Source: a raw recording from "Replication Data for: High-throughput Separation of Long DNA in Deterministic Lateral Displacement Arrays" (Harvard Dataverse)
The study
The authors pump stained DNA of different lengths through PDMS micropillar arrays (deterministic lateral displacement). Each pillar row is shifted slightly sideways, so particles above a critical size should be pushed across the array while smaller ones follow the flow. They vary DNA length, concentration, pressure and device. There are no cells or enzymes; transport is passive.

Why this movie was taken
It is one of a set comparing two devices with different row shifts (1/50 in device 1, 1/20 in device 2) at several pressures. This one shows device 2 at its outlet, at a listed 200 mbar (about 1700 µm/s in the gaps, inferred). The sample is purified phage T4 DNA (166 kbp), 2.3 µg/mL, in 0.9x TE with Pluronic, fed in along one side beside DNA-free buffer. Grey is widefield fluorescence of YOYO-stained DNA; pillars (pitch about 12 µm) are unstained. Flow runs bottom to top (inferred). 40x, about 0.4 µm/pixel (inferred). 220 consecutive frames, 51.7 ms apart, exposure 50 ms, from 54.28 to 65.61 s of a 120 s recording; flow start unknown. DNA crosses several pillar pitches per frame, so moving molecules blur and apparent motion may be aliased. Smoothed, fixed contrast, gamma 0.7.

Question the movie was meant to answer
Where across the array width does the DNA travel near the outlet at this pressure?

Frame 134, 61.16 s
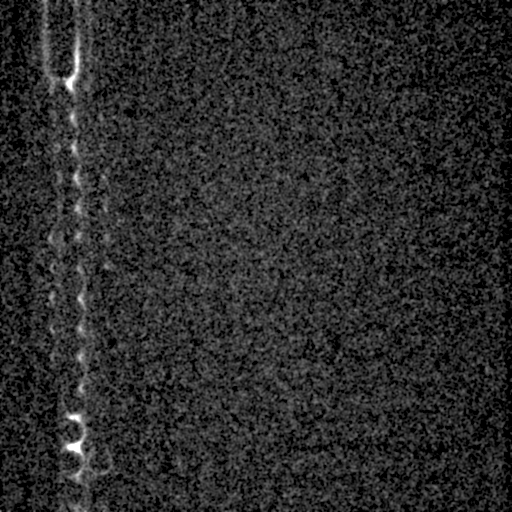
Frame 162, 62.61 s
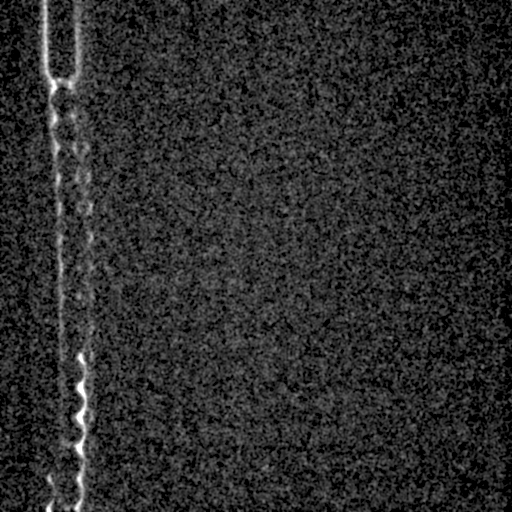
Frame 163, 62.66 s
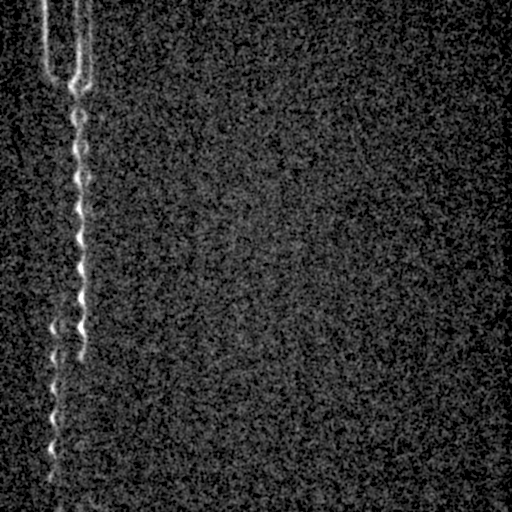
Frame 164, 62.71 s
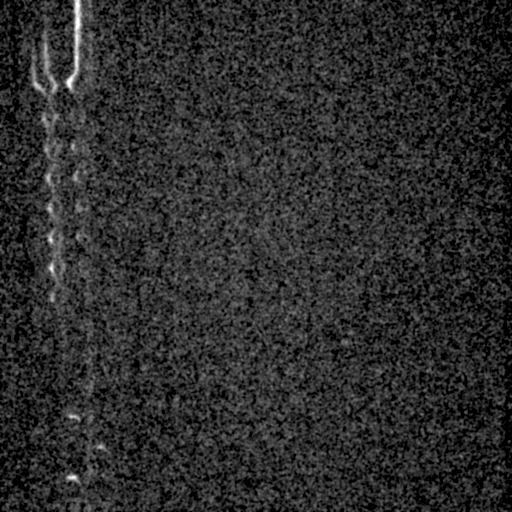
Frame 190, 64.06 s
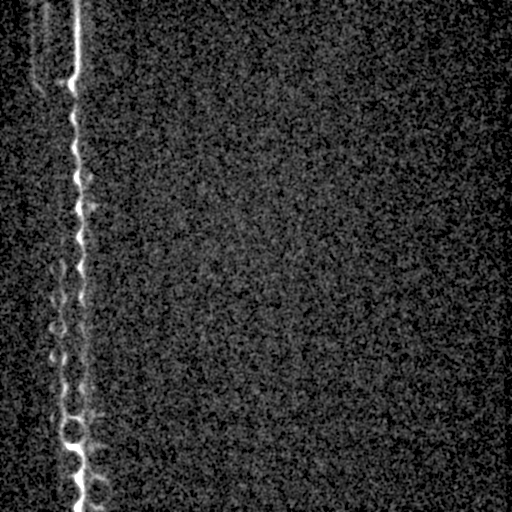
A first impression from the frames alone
T4 DNA repeatedly pools in the same two inter-post spaces, in almost the same C-shaped figure, seconds apart. Seen: at 60.07, 61.16 and 65.30 s nearly the same figure appears. Two very bright bulges lie in successive inter-post spaces, joined by an arc around the inward side of the post between them. From 65.25 to 65.30 s the bright front advances about one post, while lane DNA covers about eight posts per frame. The bulges can outshine the lane when little DNA is passing, and they stay modest while dense trains pass. Established: flow between successive posts of a column is slow, and row-shifted arrays leak sideways there. Inference: soft coils near the critical streamline are held for tens of milliseconds at the last steps of the array and then released. A local flow disturbance at the geometry change could add to this. Moderately confident of slowing, unsure about the transition.

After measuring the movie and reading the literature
DNA glows where it leaks sideways past pillars
Bright DNA blobs appear in all four sideways-stepped pillar rows in view, not in two special spaces, and the repeated C-shaped pair is about as common as chance predicts; slow sideways leakage of fluid is the likely cause, but that cause is modelled rather than seen.

Two tests that would settle the cause, millisecond exposures and a rigid-bead control, cannot be run here, and rows upstream of the field were not imaged. The cause below is therefore modelled, not seen.

In a row-shifted array each row lets about one part in twenty of a lane's flow slip between successive posts of a column. T4 DNA at 200 mbar in device 2 stays near the input side, as zigzagging objects do. The reader saw two bulges and an arc recur at the last two spaces of the array and proposed soft coils held there, perhaps helped by the transition.

The figure exists at the three times named. It is not special. All 4 of 4 visible stepped rows light up, in 63, 81, 75 and 89 of 220 frames, least at the last step; 8 of 8 fanning rows in the same column give 0 of 220. Counted by a fixed rule, the figure occurs in 20, 25 and 36 frames for the three successive pairs, against 19.3, 25.5 and 31.2 by chance. Repetition is what independent, often-occupied spaces give. Bulges also brighten with the lane, weakly. The contrast repeats at 100 mbar in another column, with the reservation that some fanning rows near the outlet there are not empty (18-35 of 220 frames).

Slow advance is partly supported: 111 of 259 bright spaces are followed by the next one downstream, against 92.5 by chance and 88 in reverse, with one of three pairs showing nothing, and lane correction weakens it. At 10 mbar one object lingers in one space, then the next, and moves sideways. That is a single case.

A Stokes model without polymer gives a dwell of ~36 ms per crossing and a frame-to-frame memory of 0.25-0.31; 0.21 is measured. Holding is thus not required. But the model fails elsewhere: it gives almost no correlation between neighbouring spaces (0.00-0.04, measured 0.15-0.28), less space light than seen, and too long a memory at 100 mbar. It also predicts no pressure dependence, whereas crossings nearly vanish at 10 and 1.7 mbar. Stretched molecules spanning several spaces, and a change from bumping to zigzag with speed, would mend this; both are inference.

The 50-ms exposure can itself compose a C from one moving molecule or several.

The source paper already describes multiple blobs in the slow areas between rows, joined by stretched segments. What is left is a routine per-row count. Interest is low.

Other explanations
1) Role of the stepped-to-fanning transition: ~5%. Counts and means are lowest at the last step, against it. Rows upstream of the field were not imaged, so only the four visible rows are tested.
2) Polymer-specific holding or hooking in the space: ~10%. For: neighbouring-space correlation and space/lane light exceed the point-tracer model. Against: memory is not longer than the passive model, and is shorter at 100 mbar. The decisive tests, millisecond exposure and a rigid-bead control, cannot be run here.
3) Successive fast molecules superposed within 50 ms: ~8% as the whole explanation, but likely responsible for many individual C figures, since their number equals chance (20 vs 19.3) and advance exceeds chance by only ~19 of 259.
4) Display, duplicated frames or stuck DNA: ~2%. Frames differ; signal is uncorrelated after two frames.

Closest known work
Nearest: PMC9611613 (source, opened): same DNA; slow zones between rows; blobs joined by stretched strands. Differs: device 1, dilute, ~21 um/s for Figure 6, displaced molecules. Left as new here: only counts per row and the stepped/fanning contrast in device 2, a routine consequence.
PMC10893274 (opened, passages): DNA accumulates and sheds in vortices between pillars in the flow direction; differs by high concentration, elastic instability, and no row shift discussed in the passages read.
PMC10603618 (opened, passages): abrupt DNA accumulation in vortices with viscoelastic waves; cites dead-zone washing.
PMC12177873 (opened, passages): zigzag versus displaced particles, migration angle rather than dwell.
Not opened: PMC12113680, PMC11946269. Leakage of 1/N of the flux per row is established DLD knowledge.

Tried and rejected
Column positions extrapolated from the DNA-free side were up to ~6 px off in the fanning rows near the DNA; replaced by measured mid-positions in a check, which raised the contrast at 200 mbar and showed non-empty fanning rows at 100 mbar. The earlier 'fanning mean 14-20' came from misplaced boxes. Centre/lane ratios in a check use that extrapolation and are only approximate; at 1.7 mbar it gave the opposite sign (fanning 0.34, stepped -0.15), and at 10 and 1.7 mbar fanning spaces do carry signal (space/lane frames 0.61 and 0.50). Light budget failed, baseline-dominated. Run lengths did not separate 200 from 100 mbar as expected. Second-column ratios at 200 mbar are unusable, throat near 0. The first model has 2-s stagnation-line tracers. Missing and not runnable: beads, short exposures, upstream rows.

